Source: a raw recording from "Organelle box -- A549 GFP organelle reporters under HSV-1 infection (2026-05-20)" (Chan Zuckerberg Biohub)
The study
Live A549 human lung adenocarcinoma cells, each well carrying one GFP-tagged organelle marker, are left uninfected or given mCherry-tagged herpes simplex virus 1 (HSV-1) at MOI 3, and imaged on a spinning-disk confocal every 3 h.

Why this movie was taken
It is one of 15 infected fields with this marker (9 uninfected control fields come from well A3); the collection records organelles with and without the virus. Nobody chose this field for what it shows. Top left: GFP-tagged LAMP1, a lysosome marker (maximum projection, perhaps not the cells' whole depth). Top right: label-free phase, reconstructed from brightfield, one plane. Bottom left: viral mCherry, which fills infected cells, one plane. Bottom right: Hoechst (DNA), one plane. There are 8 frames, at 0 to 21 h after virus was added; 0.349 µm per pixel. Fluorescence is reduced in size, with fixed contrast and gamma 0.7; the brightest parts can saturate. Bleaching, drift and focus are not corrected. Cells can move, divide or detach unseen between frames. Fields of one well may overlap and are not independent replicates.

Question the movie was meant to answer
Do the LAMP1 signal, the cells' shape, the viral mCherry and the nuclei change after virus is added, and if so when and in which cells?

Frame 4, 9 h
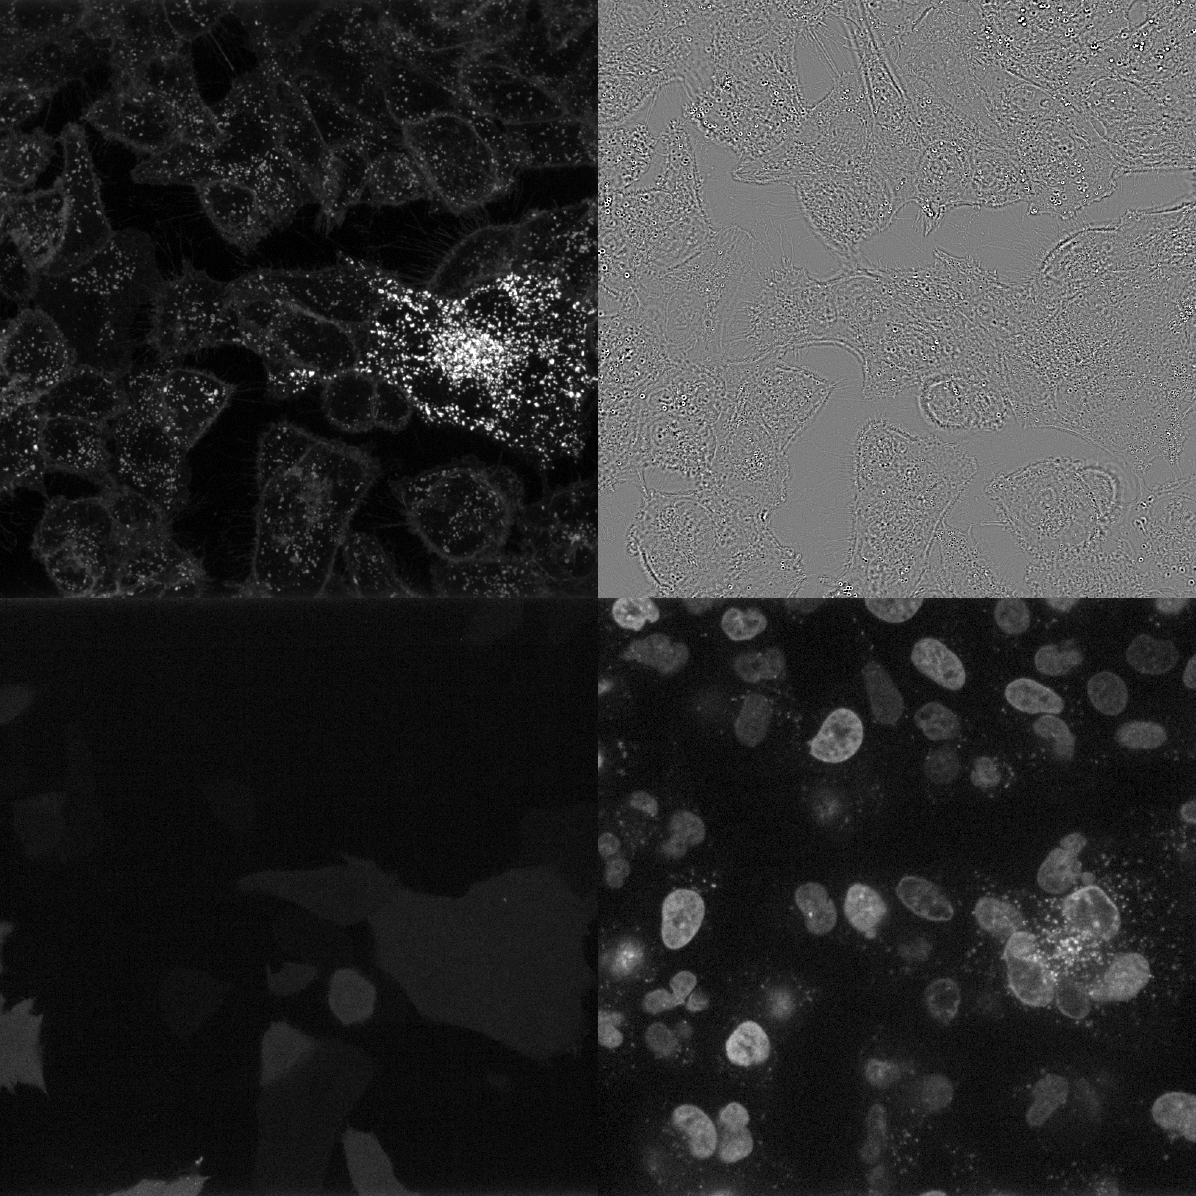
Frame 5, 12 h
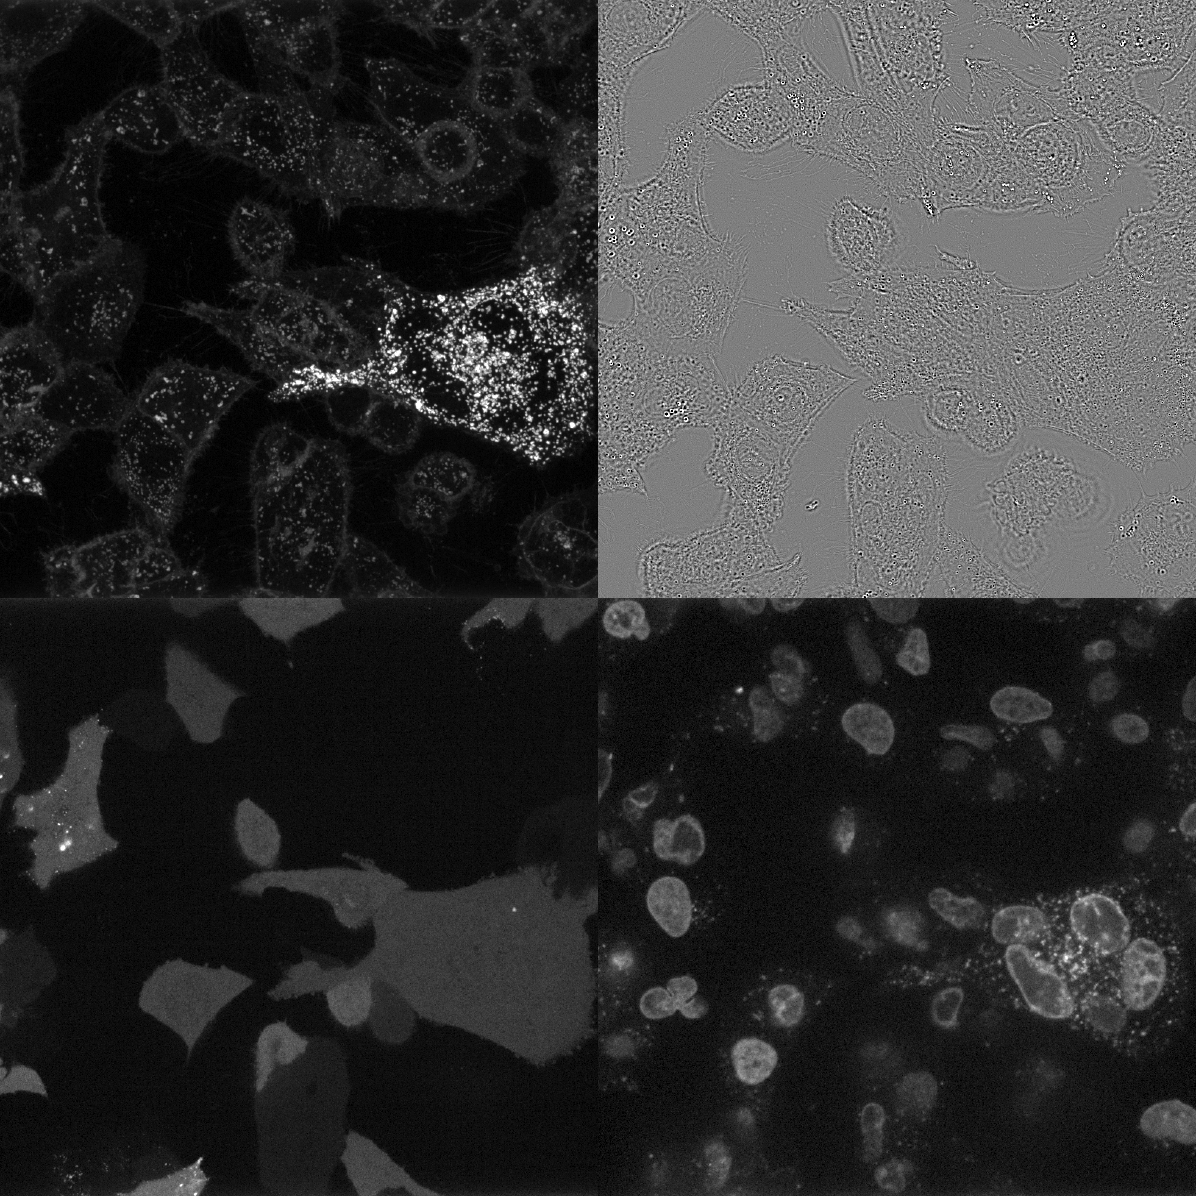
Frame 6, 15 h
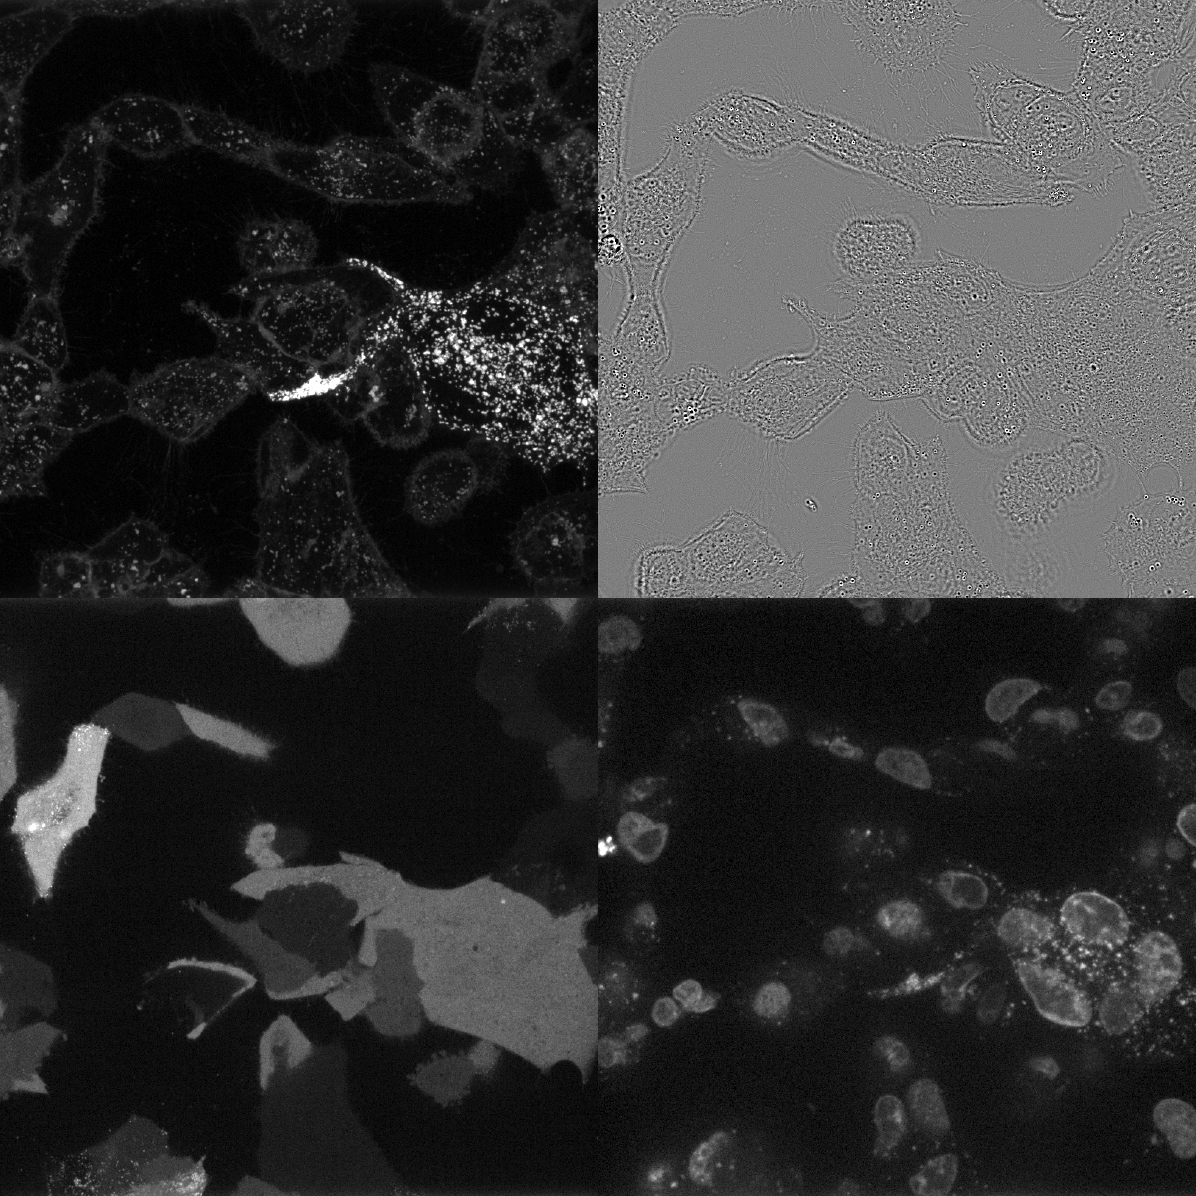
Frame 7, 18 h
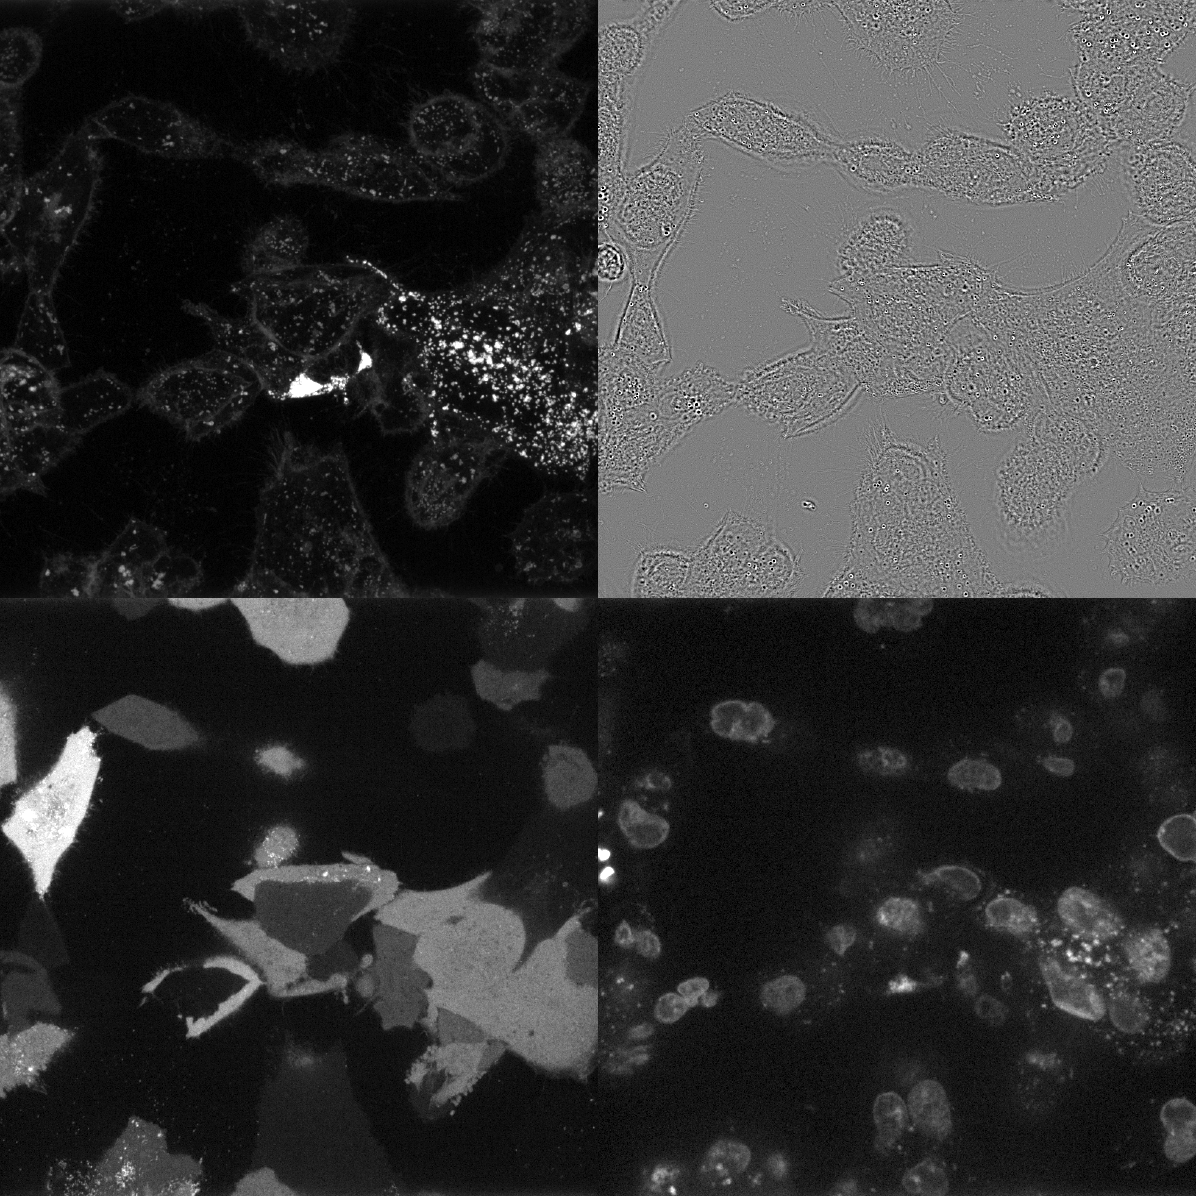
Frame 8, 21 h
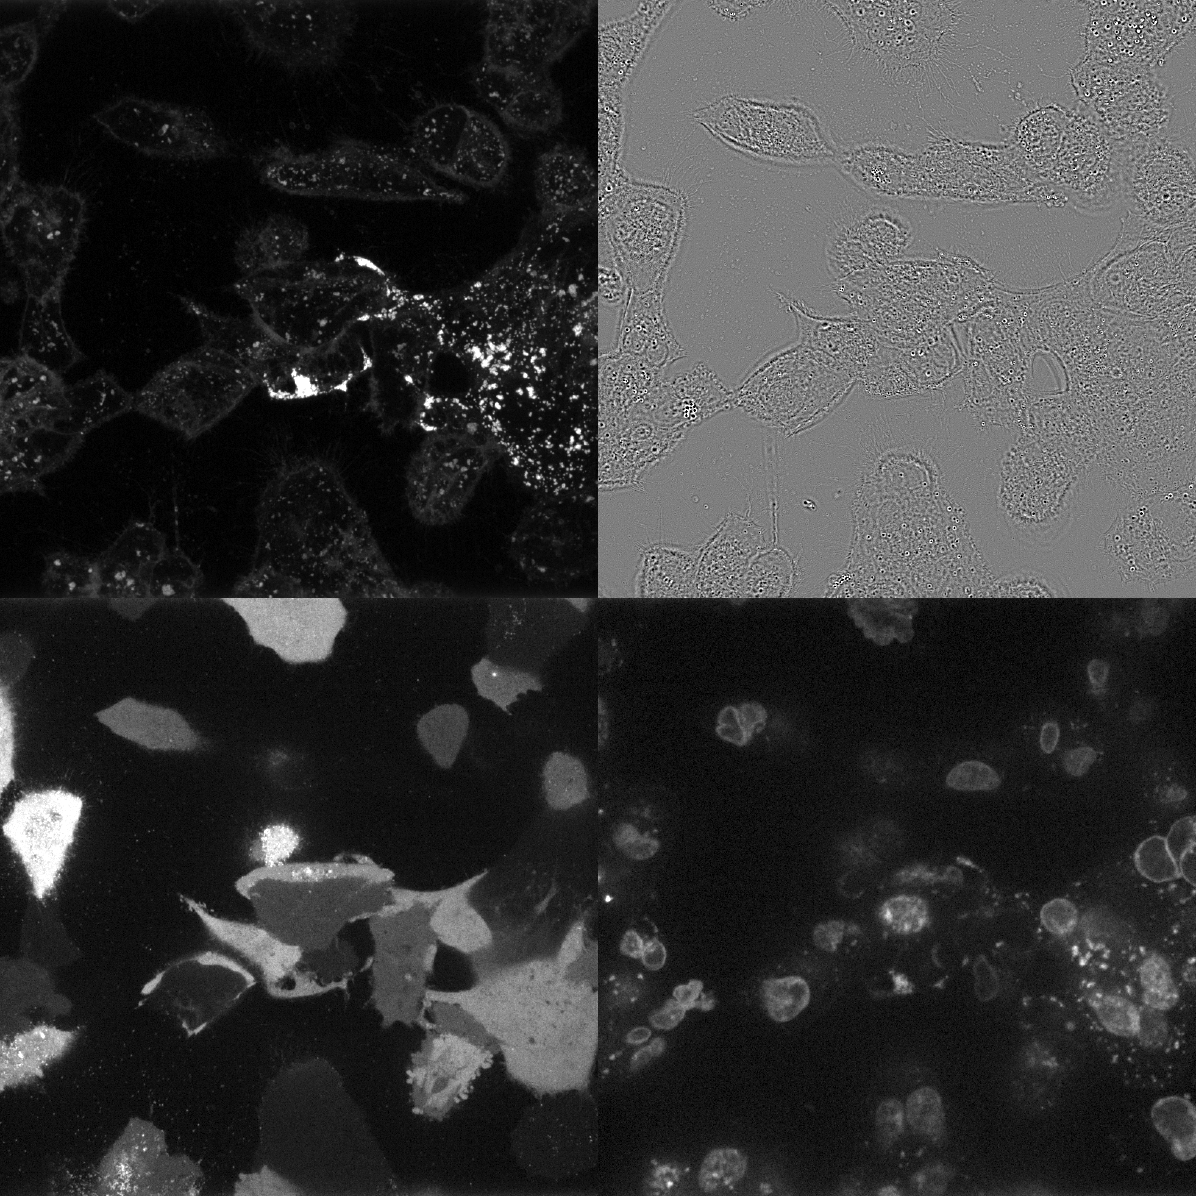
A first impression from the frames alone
Lysosomes funnel into a thin arm and become isolated there as a dense wedge. Seen: a bright LAMP1 process forms at 12 h and is densely packed at 15 h, with Hoechst-channel puncta accompanying it. By 18 h it has condensed into a wedge and a smaller piece, apparently cut off from the main vesicle field but keeping about nine-tenths of its signal, and bright LAMP1 remains there at 21 h. Inference: lysosomes may be trapped in a retracting tail, carried there on surviving microtubules, or pinched off in a cell fragment. Such loss would split the cell's lysosome pool without degradation. A thin connection could be missed, and saturation limits the signal comparison.

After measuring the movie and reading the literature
Lysosome-packed cell arm stranded as infected cell retracts
In one herpes-infected giant cell with unusually bright lysosomes, one side arm packed with lysosomes stayed in place while the cell's main lysosome field drew back, and by 18 hours it looked cut off, although a thin link could not be ruled out.

The decisive test, continuity across the neck by membrane dye, z-stack or photobleaching, cannot be run on these data. What follows is one arm of one cell.

One multinucleate cell in this field carries far more LAMP1-GFP than its neighbours, before viral mCherry appears. At 9 h a few bright lysosomes sit left of it; at 12 h they form a tapering arm joined to it. The arm's mCherry equals the main body's at 9 h (98 vs 104) and 12 h (306 vs 306), so it belongs to that cell. By 15 h the arm is a dense strip. By 18 h it is a wedge and a smaller piece, 11.7 µm from the main bright lysosomes, and 12.7 µm at 21 h. Its signal is 2.29M, 2.31M and about 1.8M at 15, 18 and 21 h. Up to 45% of bright arm pixels saturate, but unsaturated Hoechst-channel puncta agree (445k, 503k, 313k). The observation is confirmed, with an earlier start.

The best reading is stranding. Between 15 and 18 h the main bright field's edge retreats 17 µm while the tip holds, with negligible image drift. A dimmer neighbour lies in the former neck. Contraction, anchoring and transport are inferred.

Severing is about even. In the arm's core, mCherry relative to the main body falls from 0.94 to 0.75 at 18 h, as a cut-off piece would, but recovers to 0.89 at 21 h, which it should not. LAMP1-dim arm pixels were already 0.72 at 15 h, while still joined, and thin edges read low throughout. A path-connectivity test failed its control. A thin bridge or late fusion with the left neighbour would explain the recovery. The maximum projection could hide a lysosome-free bridge, and 3 h sampling misses the event.

No comparable wedge appears in 0 of 3 other infected or 0 of 2 uninfected fields, though none has so bright a cell. The virus cannot be called the cause: thin LAMP1-filled processes existed at 0-3 h. Some of the main body's loss may be exit from the view.

The record has no paper. Nearest known and opened is cell fragmentation after failed rear retraction with Bartonella BepC (PMC7842913); smaller remnants are migrasomes and retractosomes (PMC11473597). Nine searches found no lysosome-packed fragments of HSV-1-infected cells, a limited search. This is one new instance of a familiar process.

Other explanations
1. Still attached by a fine neck free of bright lysosomes (about 40%). For: mCherry recovery to 0.89 at 21 h; threads persist between the two pieces. Against: 11.7-12.7 µm gap over two frames. Not testable here.

2. A separate cell from the start (about 5%). For: the 9 h island looks separate in the mCherry plane. Against: no visible nucleus, mCherry equal to main at 9 and 12 h, GFP continuity at 12 h.

3. Fused with or engulfed by the bright left neighbour by 21 h (about 15%; would also explain the mCherry recovery). For: neighbour mCherry 200, 798, 1237 at 15-21 h, touching a ring-shaped wedge. Against: bright lysosomes do not spread into it.

4. Active transport into the arm, additional to the main explanation. Signal rose 47% from 12 to 15 h and the tip crept outward. Squeezing or a thicker arm would look the same.

5. Saturation or projection artefact: rejected as the whole cause. The unsaturated single-plane Hoechst-channel puncta show the same wedge. Hoechst and GFP correlate only moderately in arm vesicles (0.28-0.49), so this is a rough check, and bleed-through is not excluded.

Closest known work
Nearest opened: PMC7842913 (passages). The Bartonella effector BepC causes failed rear retraction, elongation and final fragmentation of host cells. Same: a stretched cell breaks up. Differs: bacterium, single effector, lysosomes not examined in the passages read. What is left as new: one lysosome-packed piece of an HSV-1-infected giant cell.

PMC11473597 (opened, passages): migrasomes (about 2 µm) and retractosomes (50-250 nm) left on retraction fibres. Differs: this wedge is over 20 µm long and packed with lysosomes.

PMC2882321 (opened, passages): HSV-1 ICP0 dismantles microtubules; no cell fragments or stranded lysosomes in the passages read.

PMC12376581 (abstract only): tumour cells shed nucleus-free fragments under shear. Differs: flow-driven, no virus.

PMC13503823 (abstract only): endo-lysosomes gather in the T cell uropod; no loss of the rear in the abstract.

PMC6249643 (abstract only): label-free live imaging of HSV cytopathic effects; no lysosome marker in the abstract.

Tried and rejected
- Bottleneck connectivity in GFP and mCherry: failed its positive control, so not used.
- mCherry lag as proof of severing: re-run by depth within the arm. Core falls to 0.75 then recovers to 0.89; edges are low throughout. Equivocal. In the thin upper arm, depth 1-2 px gives 0.94, 0.83, 0.73 at 15-21 h, a similar decline.
- Image drift as the cause of the gap: rejected.
- Opening-based count of dense patches across 6 movies: finds the known wedge, but its absolute threshold favours this bright cell.
- The 0.3 µm gap at 15 h in a check may include a neighbour's vesicles, and the 3.5 µm at 12 h is measured between beads.
- One merge image in a check had broken colour scaling and was ignored.

